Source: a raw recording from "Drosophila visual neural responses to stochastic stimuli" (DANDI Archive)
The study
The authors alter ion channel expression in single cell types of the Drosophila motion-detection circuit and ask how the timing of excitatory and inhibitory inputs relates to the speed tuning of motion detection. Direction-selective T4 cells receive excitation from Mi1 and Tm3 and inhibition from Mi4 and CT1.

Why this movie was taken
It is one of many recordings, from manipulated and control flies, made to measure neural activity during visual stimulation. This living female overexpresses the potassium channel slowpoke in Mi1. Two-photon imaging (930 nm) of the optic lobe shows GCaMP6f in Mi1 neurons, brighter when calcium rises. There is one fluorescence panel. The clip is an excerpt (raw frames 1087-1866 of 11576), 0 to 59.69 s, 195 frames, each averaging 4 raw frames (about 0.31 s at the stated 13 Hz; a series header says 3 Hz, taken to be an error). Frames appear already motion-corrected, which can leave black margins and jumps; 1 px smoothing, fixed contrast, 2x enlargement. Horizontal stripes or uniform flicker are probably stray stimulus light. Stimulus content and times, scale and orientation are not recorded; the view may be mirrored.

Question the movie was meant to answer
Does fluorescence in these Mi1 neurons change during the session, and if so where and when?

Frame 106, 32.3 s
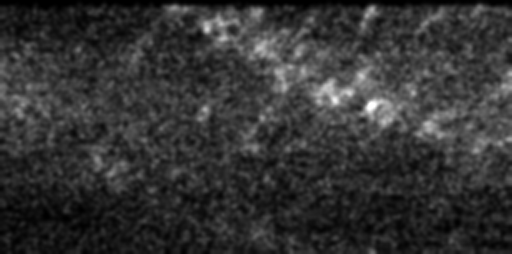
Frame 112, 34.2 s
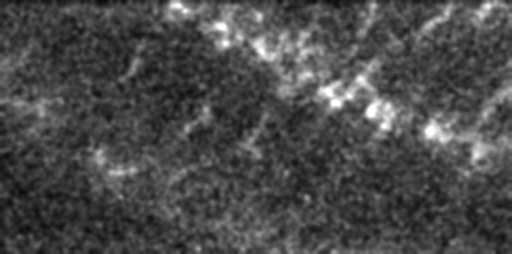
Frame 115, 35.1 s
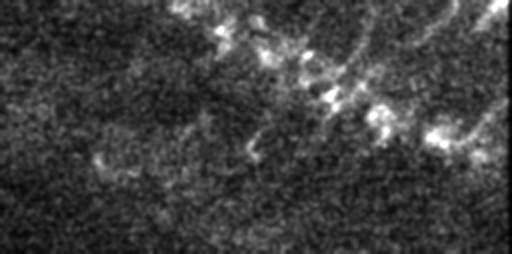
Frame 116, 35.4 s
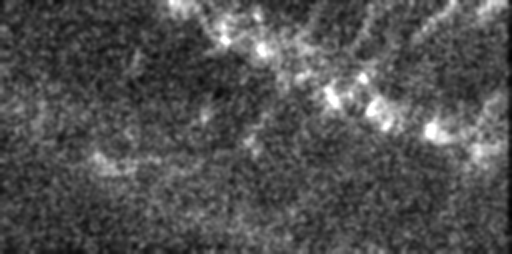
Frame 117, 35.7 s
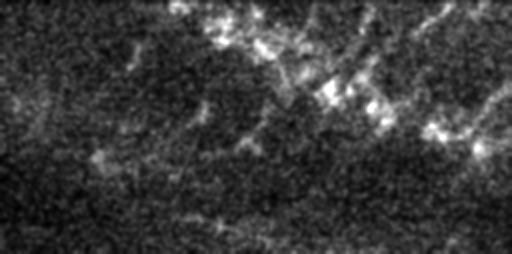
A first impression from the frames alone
Mi1 calcium is high when stray light fluctuates slowly, so Mi1 may report dynamic contrast rather than a brighter half-cycle. Seen: in the striped phases the stray light is fine and regular and the tissue glow fairly steady. In the stripe-free phases the glow changes strongly between frames and within a frame: dark at 33.8, 35.7 and 42.5 s, bright at 34.2, 35.4, 43.4 and 56.6 s, and split into lit and dark zones at 54.5 and 56.0 s. The arbors stay high through both dark- and bright-background frames (33.8 versus 34.2 s, 35.4 versus 35.7 s). Inference: the stripe-free half may be a time-varying stimulus and the striped half a steady grey with display refresh. The sustained signal could then be rectified calcium integrating repeated ON events faster than GCaMP6f can resolve, rather than tonic depolarization to a higher mean light level. The notes assumed that the brighter half drives Mi1; this alternative fits the raw stray light at least as well.

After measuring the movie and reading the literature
Stray light shows flicker alternating with steady grey
Screen light leaking into the microscope suggests that three flies saw about five seconds of random flicker alternating with five seconds of steady grey, and in two of them nearly all imaged Mi1 branches held more calcium during flicker without a clear rise in average brightness, as expected for cells that respond to brightening.

Mi1 neurons carry brightening signals to T4. The reader saw tissue glow fluctuate when Mi1 arbors were bright, and suggested a time-varying stimulus then and steady grey otherwise, so that Mi1 reports contrast rather than brightness.

First, what fails or cannot be tested. No stimulus log or unaveraged lines exist here, and no movie has graded contrast at fixed mean. Within stripe-free phases recent light variability does not raise arbor calcium in any of 3 flies, and is negatively related in the main movie. One fly, rec_15982722, follows preceding light, has a slightly brighter flicker phase (10 of 12 changes after correction) and shows no rise in half its arbor tiles. So 'contrast instead of brightness' is not supported.

The observation itself holds. The screen is dark until 26.7 s; then stripes and fluctuation alternate about every 5 s. Since rows are time samples, the stripes are a 180 Hz carrier and the other light holds each value about 32 ms. Light variability is higher in the stripe-free phase at 29 of 29 phase changes across 3 slo flies. With the dataset's 'stochastic stimuli' title, random flicker alternating with grey is the best account.

Calcium is higher in flicker at 6 of 6 changes and 44 of 46 tiles here, 11 of 11 and 43 of 44 in rec_15983271, and 11 of 12 but only 21 of 40 in rec_15982722. Uncorrected light is also usually higher (25 of 29), but out-of-focus GCaMP contributes; corrected light is higher at 3 of 6 and 1 of 11 changes in the first two flies. The dark-to-grey step, larger in mean light, gave a smaller, decaying rise. In two flies flicker thus raises Mi1 calcium without a demonstrated mean-light increase; the bound is about 10% and depends on the glow correction.

Could processing have made this? Averaging four frames reduces light variance and hides calcium steps under 0.31 s, but cannot create phase-locked 180 Hz stripes or a 32 ms hold; both time scales assume 13 Hz and negligible flyback. Motion correction creates margins and blurs lines; large shifts were excluded, axial shifts were not. The excerpt leaves only 3 flicker phases in the main movie and truncates the last grey one. Fixed display contrast with 0.02% saturated pixels is not the cause.

A rectifying ON neuron predicts both the raised mean in flicker and some light-following; that mechanism is inferred. Mi1 also has a plateau to steady light (PMC13211874), and contrast-switching noise has been used on Mi1 (as described in PMC10256145). The source paper could not be opened. What remains is a method point: stray light recovers stimulus phase in strong-leak recordings (3 of 6 movies).

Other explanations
(1) Stripe-free half is brighter and Mi1 follows luminance: about 20% as sole cause in main and other2, and a real contributor in other3. For: uncorrected light higher at 25 of 29 phase changes (5/6, 10/11, 10/12); other3 corrected light higher at 10 of 12 and arbors follow preceding light; uncorrected epoch r 0.95 in other2. Against: corrected light higher at only 3 of 6 (main) and 1 of 11 (other2), while arbors rise at 6/6 and 11/11; corrected epoch r falls to 0.34 in other2; stripe-free frames with bg below grey mean still have raised arbors in main (287 v 238, n=20) and other2 (543 v 426, n=34), not other3 (768 v 790, n=42). The correction is the weak link: slope r=0.67 in the dark, and in other2/other3 it was fitted in grey phases.
(2) Stray light leaking into arbor measure: about 3%; same-row subtraction, and 2.5-fold light change moves arbors 4%.
(3) Focus or brain movement locked to phase: about 7%; y-shift near 47-50 s dims arbors, but the effect survives exclusion. Axial shift untested.
(4) Spontaneous slow modulation: about 5%. It occurs with the screen dark; phase consistency 28 of 29 argues against.
(5) Slowpoke effect: untestable; no labelled control phases.

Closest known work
Nearest opened: PMC10256145 (passages). GCaMP6f in Mi1 and Tm3, projector refreshing at 180 Hz (matches our stripes), stochastic noise surrounds; describes Matulis et al. 2020 as full-field stochastic binary noise switching between low and high contrast, Mi1 included. Same: Mi1 under noise contrast changes. Differs: gain and kinetics, not mean calcium read against stray light; no slo. Left as new: only recovery of stimulus phase from stray light in unlabelled recordings, a method point; no new biology.
PMC13211874 (passages): Mi1 full-field flash gives transient then sustained plateau; ternary noise gives fast ON/slow OFF filter. Same: transient to light onset; plateau means Mi1 also carries luminance. Differs: no noise v grey mean.
PMC8967382 (passages): reports Matulis result that Mi1 adapts almost instantaneously to contrast; otherwise lamina neurons.
PMC11450186 (passages): luminance gain control; no Mi1 measurement seen.
Tried, not in collection: PMC7003801 (Matulis 2020), PMC4243710 (Behnia 2014).

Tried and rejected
Uncorrected background as photometer: holds arbor glow. Trailing mean-light r of 0.55-0.69 as luminance coding: disappears in main and other2 after epoch detrending, stays in other3. Recent variability as predictor: null by frames, negative by lines, though the same test detects the light effect in other3. Epoch-level light SD v arbors: +1.00 in main but n=3, +0.66 in other2 (n=6), -0.84 in other3 (n=7), so inconsistent. Labelling control phases by 180 Hz power: too weak in other4 and other5 and not scored in other6. In the kernel fit the phase label stands in for contrast, so its R2 is not evidence for contrast specifically.

